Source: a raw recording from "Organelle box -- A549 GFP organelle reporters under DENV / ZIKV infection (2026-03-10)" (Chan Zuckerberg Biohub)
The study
Live A549 human lung adenocarcinoma cells, each well carrying one GFP-tagged organelle marker (NPM1, H2BC21, ACTB, SLC3A2 or G3BP1), were imaged in 3D every 6 hours on a spinning-disk confocal, in two uninfected wells, a dengue-infected well and a Zika-infected well per marker.

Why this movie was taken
It is one of 16 fields from dengue well C4 with the SLC3A2 marker, in a collection that lets organelles and cell shape be compared between infected and uninfected cells. It was not chosen for what it shows. Left: GFP-tagged SLC3A2, a plasma membrane marker, as a maximum projection that may not span the whole cell depth (gamma 0.7; the brightest parts can saturate). Right: label-free phase reconstructed from brightfield, one plane. Four frames, at 0, 6, 12 and 18 h after the first; filming began a few hours after virus was added, and the dose is not given. Scale 0.353 µm per pixel. No channel reports which cells are infected. Cells can move, divide or detach unseen between frames. Bleaching, drift and focus are uncorrected. Fields of one well may overlap and are not independent replicates.

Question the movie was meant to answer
Do the SLC3A2 signal, cell shape and cell number change over 18 h in a dengue-exposed well and, if so, how does this compare with uninfected and Zika-exposed wells?

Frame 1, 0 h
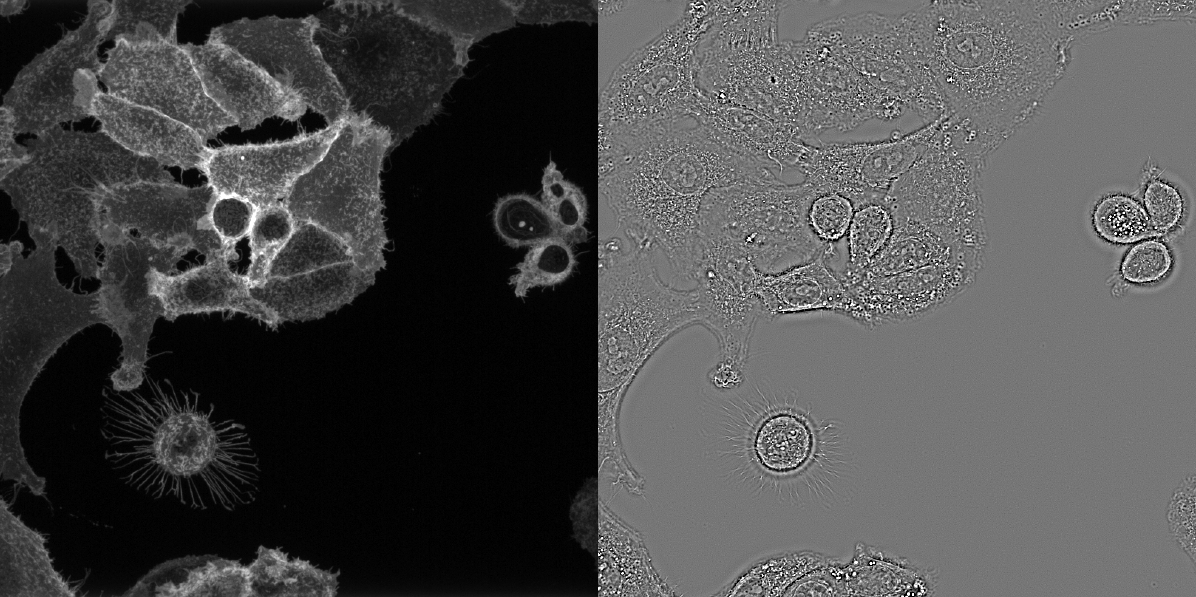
These A549 cells are lung epithelial cells that spread on the substrate and form loose islands. GFP-tagged SLC3A2 (CD98 heavy chain) marks their surface: in other work it pairs with light chains such as LAT1 to exchange amino acids, and it binds β1 integrins, linking nutrient supply to adhesion. Dengue virus normally enters by endocytosis and replicates on remodelled ER membranes over roughly a day, so the experiment asks whether infection secondarily alters this surface protein, cell shape or cell number. Nothing here identifies infected cells.

At this early stage most cells are flat and well attached. SLC3A2 outlines their contacts and speckles their surfaces, probably on microvilli and small membrane folds, while fine protrusions fringe free edges and gaps. Neighbouring cells differ markedly in SLC3A2 signal, which may reflect uneven expression or cell thickness.

A few cells are round. One, alone below the island, is ringed by long radial fibres, probably retraction fibres left where a spread cell pulled in; this fits mitotic rounding, though no chromosome plate is resolved, or the start of detachment. Two adjacent round cells within the island and an isolated trio could be recent daughters, weakly attached cells or stressed cells. Rounding alone therefore cannot be attributed to dengue.

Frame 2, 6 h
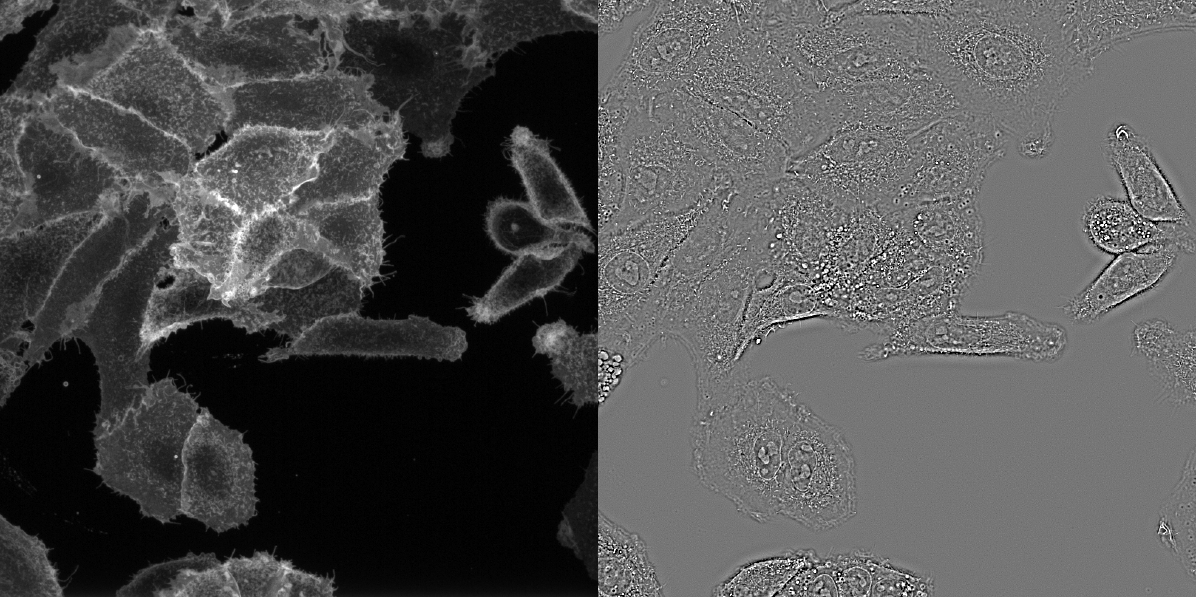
The solitary round cell has most likely divided. In its place two spread cells lie side by side, each with a clear nucleus, joined by a SLC3A2-lined contact and roughly covering the old fibre footprint. This favours mitotic rounding over detachment, which in other work also leaves retraction fibres (PMC10165398). A SLC3A2-poor island cell already touches one daughter. Division itself fell between frames, so migration into the site cannot be fully excluded.

Other cells also gained adhesion: the island's round pair is no longer round, probably having flattened into the crowded, SLC3A2-rich cluster there, and two of the isolated trio have elongated. The third stays round with an internal SLC3A2 spot about 2.5 µm wide, where there were two smaller ones before; this could be a large endocytic vesicle or enclosed membrane. Cells now cover about 58% of the field, up from 46%, and the island closed most of its gaps. A new elongated cell lies below the cluster, and a fresh dotted SLC3A2-positive trail lines up with its narrow end, probably membrane shed as it crawled.

Dense granules in the crowded cluster could be vesicles, lipid droplets or overlapping cells. Overall, spreading and probable division dominate, with no clear dengue-specific damage.

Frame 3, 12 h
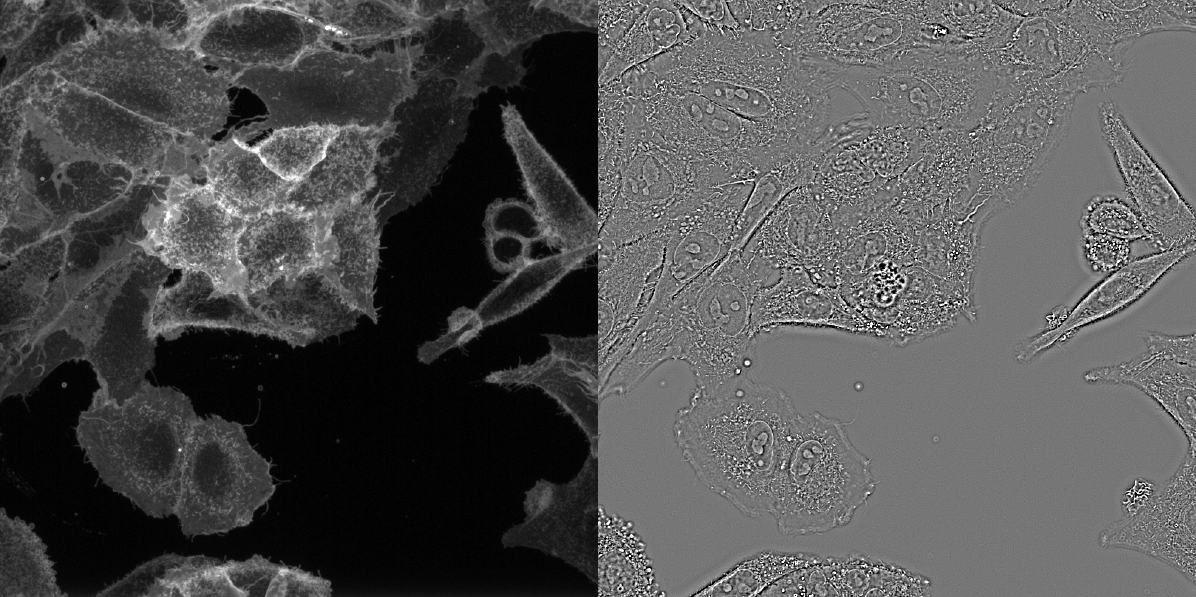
The island is remodelling more than degrading: cells exchange neighbours while the SLC3A2-rich cluster holds together. Its large upper cell can no longer be followed, and a small, strongly outlined cell lies near its place; contraction, division or rearrangement could explain this. A gap has opened above the cluster, spanned by thin strands, probably retraction fibres left as neighbours pulled apart. The elongated cell below has left its place, probably by migrating or joining the island, and a SLC3A2-poor cell now extends along the cluster's free flank.

The trio's round cell has become two unequal, granular, SLC3A2-lined lobes with scalloped rims. Division without spreading is possible, but blebbing or early fragmentation fits at least as well. Its two neighbours remain long and attached. A cell at the field's corner, smooth-edged or spiky before, now also has a beaded margin, probably small blebs or vesicles. Within the cluster, phase-dense spheres have gathered into a body about 11 by 16 µm beside a nucleus and a few SLC3A2 spots, possibly swollen endosomes, lipid droplets or an engulfed or overlying body.

The presumed daughters stay paired and well spread. No widespread rounding or SLC3A2 loss has appeared, and no change can be assigned to dengue.

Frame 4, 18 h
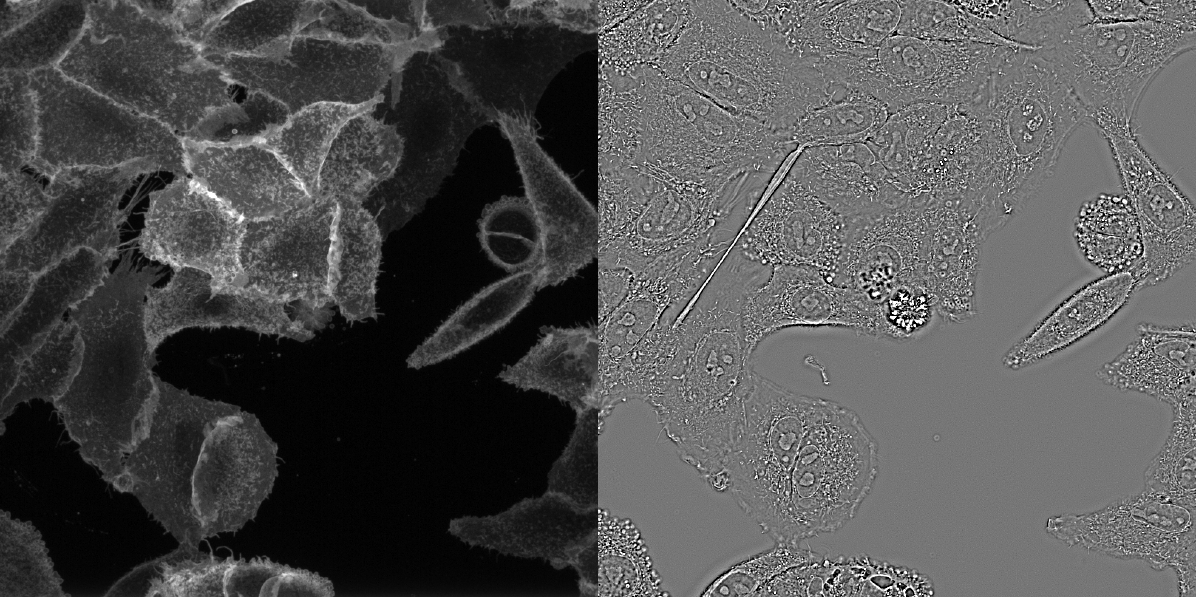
The epithelium is still migrating and joining up, but SLC3A2 is now dimming. A SLC3A2-poor cell between island and presumed daughters has broadened its existing contact with them, and the daughters' lower edge now bridges to the neighbouring cell group. One daughter seems to overlap its sister along a SLC3A2-rich fold, their nuclei pressed together. The trio's upper cell has met an island cell. The cluster has straighter borders, while a new gap on one side is spanned by fine strands, probably retraction fibres.

The trio's two lobes have compacted into one round profile with a beaded rim, split by a curved SLC3A2-lined septum. An unspread doublet fits, but beading keeps blebbing or stress likely. Beads also rim the corner cell and a cluster cell.

A second dense granular body, about 15 µm wide, sits at the cluster's margin under weak, petal-like SLC3A2 membrane, where a flat cell lay at 12 h. That cell has probably died and blebbed; extruded material is an alternative.

Mean SLC3A2 over cell-covered area fell about 13% since 12 h, in the cluster and, less, in the presumed daughters. Flattening, focus or lower surface protein could explain this. Bleaching alone fits poorly, because three uninfected fields on the same schedule changed by no more than about 2%. Infection remains a possible cause, not a demonstrated one.

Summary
A549 cells hold onto substrate and neighbours through a dynamic membrane, marked here by SLC3A2, which in other work supports amino-acid transport and integrin signalling (PMC10562705). At 0 h most cells were spread in a loose island; a solitary cell was round and ringed by probable retraction fibres. By 6 h two spread cells occupied its place, most likely daughters of an unseen division, already touching an island cell. The island's round pair was gone, probably flattened into the SLC3A2-rich cluster, many gaps had closed, and two cells of the isolated trio had elongated. At 12 and 18 h island cells exchanged neighbours and opened and closed gaps, while the daughters stayed paired and by 18 h bridged to a second group. The trio's third cell never spread: it became two scalloped lobes by 12 h and a round, septated, beaded body by 18 h. Beaded margins appeared on a few other cells. Phase-dense spheres gathered in the cluster at 12 h, and at 18 h a dense granular body replaced a flat cell at its margin, probably a local death. SLC3A2 signal dimmed between 12 and 18 h. Adhesion and migration dominated, with late signs of stress in some cells.

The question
Partly. Cell shape changed: rounded cells apparently gave way to spread or elongated ones (0 to 6 h), then a few margins became beaded (12 to 18 h). SLC3A2 stayed at contacts and free edges, but its mean over cell-covered area fell about 15% from 6 to 18 h. Another field of this dengue well fell about 16% and one Zika field about 11%, while three uninfected fields rose 2 to 4%. Bright phase granules per cell area followed the same split, rising from 0 to 18 h in the three infected-well fields and falling in the uninfected ones, although focus and cell thickness affect that count. Cell cover grew from 46% to 65% here, a relative gain of 41%, against 28% in the other dengue field, 9% in the Zika field and 43 to 56% in the uninfected fields, so this field spread almost like a control. Cell number probably rose by one division, but border crossing and overlap prevent a net count. No widespread rounding or detachment appeared. The split is suggestive only: few fields, one dengue and one Zika well, projections that may miss cell depth, and no infection marker, so dengue cannot be named as the cause.

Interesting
1. The trio's round cell carried internal SLC3A2 spots (two at 0 h, one at 6 h), then two compartments (12 h) and a curved septum with a beaded rim (18 h), while its neighbours spread. It may have divided without respreading; cell-in-cell engulfment or blebbing is possible. Confidence is low to moderate. Minute-scale 3D imaging with DNA and viability dyes would distinguish these.

2. Phase-dense spheres (12 h) and the later granular body with weak SLC3A2 petals (18 h) sit close together in the cluster. They could reflect a dying cell and its uptake, extrusion, swollen vesicles or lipid droplets. Similar granular bodies occur in an uninfected field, so they are not specific to dengue. Confidence in any one is low. Annexin V, lysosome and lipid dyes, plus dengue NS3 or dsRNA staining, would test this.

3. SLC3A2 dimmed late in both dengue-well fields but not in uninfected ones. In other work dengue-infected A549 cells show eIF2α phosphorylation by 24 h, a stress signal that can restrain translation (PMC2045667), so reduced supply is one guess; internalisation or a changed cell height are others. Confidence is moderate for the pattern, low for its cause. Integrated 3D signal and surface antibody staining in more wells, with an infection marker, would test it. SLC3A2-rich and SLC3A2-poor cells also stayed side by side for 18 h, so the mix of cells in a field affects any average.

